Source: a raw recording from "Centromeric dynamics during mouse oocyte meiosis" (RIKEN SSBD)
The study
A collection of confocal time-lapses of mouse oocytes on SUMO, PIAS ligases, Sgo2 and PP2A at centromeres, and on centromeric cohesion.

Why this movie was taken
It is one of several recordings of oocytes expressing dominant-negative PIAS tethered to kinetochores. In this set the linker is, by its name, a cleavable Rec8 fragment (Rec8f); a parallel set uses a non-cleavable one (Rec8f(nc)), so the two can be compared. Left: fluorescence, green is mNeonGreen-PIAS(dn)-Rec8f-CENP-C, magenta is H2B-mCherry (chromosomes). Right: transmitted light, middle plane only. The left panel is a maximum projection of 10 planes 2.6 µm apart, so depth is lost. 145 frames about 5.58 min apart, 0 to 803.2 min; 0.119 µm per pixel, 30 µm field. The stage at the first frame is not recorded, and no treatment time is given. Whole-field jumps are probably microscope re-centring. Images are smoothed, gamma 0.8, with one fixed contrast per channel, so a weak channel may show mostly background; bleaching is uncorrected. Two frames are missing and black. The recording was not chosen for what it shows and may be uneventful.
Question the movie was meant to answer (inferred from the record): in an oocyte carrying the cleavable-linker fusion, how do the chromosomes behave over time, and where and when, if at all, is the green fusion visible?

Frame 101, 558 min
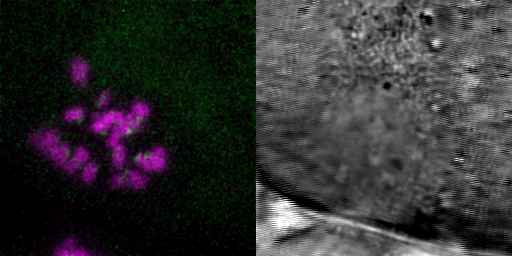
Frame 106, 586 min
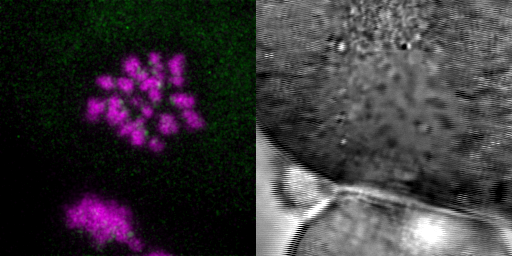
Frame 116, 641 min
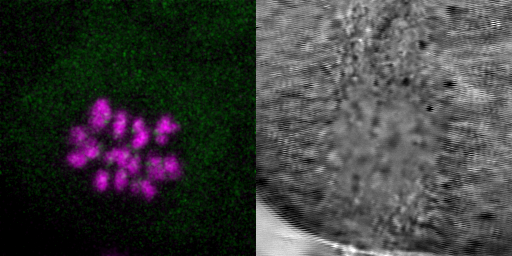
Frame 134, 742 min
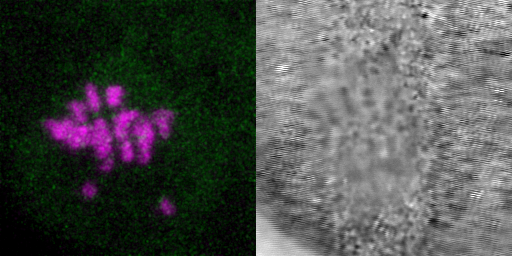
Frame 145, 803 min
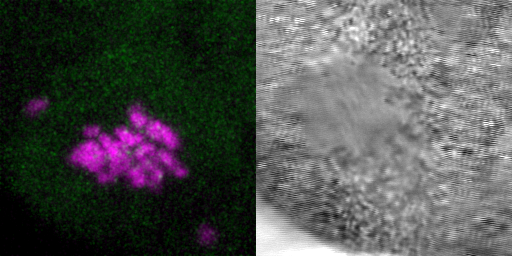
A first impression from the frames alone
A doublet outside the group comes together, then divides into two bodies of about half signal each. Frames: two touching bodies at 697 min appear as one at 703-720 min, as two at 725 min, and are about 4 µm apart at 731 min, each with about half the joint H2B signal. Inference: this may be a live sister separation away from the plate during meiosis II. If so, cohesion is lost chromosome by chromosome and not through global separase activity, because the rest of the group stays together. Two chromatids meeting and parting by chance would look similar in projection.

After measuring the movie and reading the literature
Two loose half-chromosomes meet, then part again
Two small chromosome pieces outside the main group touch for about half an hour and then part, but at least one of them was very probably already a loose half-chromosome before they met, so this is not good evidence of a chromosome splitting.

The depth check that would decide contact cannot be run: only a projection of planes 2.6 µm apart exists. Overlap in depth could have produced the single blob, and coarse planes could dim small bodies. Nor can poles, centromere number or sister identity be read.

The reported pixel sequence is mostly right, for one event in one oocyte. At frame 126 two bodies touch; at 127, 128 and 130 they look like one, but at 129 two maxima remain; at 131 they are two; at 132 they lie about 4 µm apart with 46% and 54% of their signal.

The earlier history changes the reading. A small body is outside the group in 6 of 6 frames from 120 to 125; at 125 there is a second, and a third at the group's edge. At 126 there are four, two forming the doublet. Isolated bodies after the first division, taken as paired sisters, have median signal 29.8k (n=11). Free bodies from frame 119, outside touching pairs, have median 13.9k (44 bodies in 24 of 27 frames), and none of the 44 reaches the smallest of the 11. Group signal does not fall. Half-size bodies first appear at frame 107, about 105 min before the doublet. Equal halves thus fit two single chromatids meeting as well as a split.

Linking is the weak point. If all three small bodies of 125 stay outside, at least one must be a doublet member in all 24 possible links, most cheaply the tracked one. The other member, in that cheapest link, comes from the group without a history; only the second-best link gives both a history. A live split is therefore unlikely, about 10%, since the tracked body would have to jump 5.9 µm, but it is not excluded. The 28 min contact also speaks against mere passing. Only one other touching pair was seen, at frame 133.

Among five other movies, free half-size bodies occur in 30 of 50 late frames of L38 (cleavable) and 29 of 56 of mut_L9 (non-cleavable, with many intermediate sizes), in 0 of 65 of mut_L11, and less clearly in L52 and L20. They are not confined to one linker; no rates follow.

The likely source, Ding et al. 2018, could not be opened; a later paper cites it for SUMO and PIAS keeping pericentromeric cohesion after anaphase I. Dispersal and return of single chromatids in living mouse eggs with reduced Rec8 is published (PMC9858517). What remains new is one lasting pair. When and how cohesion was lost, and whether separase took part, are untested here. I judge it most likely an ordinary encounter of loose chromatids.

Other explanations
1. A dyad left the group between 125 and 126 and split by 132 (about 10%). For: joint signal 20.4-26.4k overlaps the lower dyad range, equal halves, lasting contact. Against: the tracked single would have to jump 5.9 µm to another position (its previous steps were 0.3-3.0 µm) and the edge body go back into the group, all in one interval; at 126 it is already two bodies.
2. Sisters that separated earlier and met again: included in the 80%, not testable without identity.
3. Depth overlap without contact: also included; compatible with the blobs at 127-130, but two maxima at 126, 129 and 131 show closeness in the image plane only.
4. Half-size bodies are whole dyads dimmed by 2.6 µm plane spacing or seen end-on, or are fragments (about 10%). Could lower single values and their 5.8k tail; less likely for 44 of 44 across 24 frames, but not excluded.
5. Repeated frames or bleaching: no duplicates in 123-134, group total does not fall.
Cohesion lost one chromosome at a time without separase: not tested; half-size bodies already at frame 107 are compatible with loss at or after the first division as well as later loss.

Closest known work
Nearest: PMC9858517 (opened at passages): live mouse metaphase II eggs with Rec8 partly degraded; sisters separate gradually, single chromatids disperse, and about 62% of misaligned ones return to the equator within 3 h. Same: half-size bodies leaving and rejoining the group. Different: Rec8 Trim-Away, no PIAS construct; no meet-and-part pair in the passages read. Left as new: only one pair staying together about 28 min, seen once, in projection.
PMC12436617 (opened): single sisters in metaphase II when separase stays active across the meiosis I-II transition; cites Ding 2018.
PMC7617652 (opened): single chromatids in human meiosis II after loss of SGO2 protection.
PMC8629431 (opened): single chromatids at the first division after loss of centromeric REC8.
PMC5454377 (not opened, abstract opening only): premature sister separation in mouse meiosis II linked to securin loss at meiosis I exit.

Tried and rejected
Hand-picked calibration (23 singles, 9 dyads, ratio 0.43) replaced by unselected lists (44 and 11, ratio 0.47). Same-time dyad isolation at thresholds 60 and 80: cores are truncated or merged, inconclusive. Watershed counts in the group: 13-22 objects, too overlap-dependent to count chromosomes or split sisters. Linking by least displacement: identities ambiguous at 125-126. Transmitted-light registration: field shifts, so positions were taken relative to the group. Earlier statements that encounters are 'not rare' (2 episodes only) and that the green signal on the bodies is uninformative (not properly tested) are withdrawn. z-stack check: cannot be run on this copy.

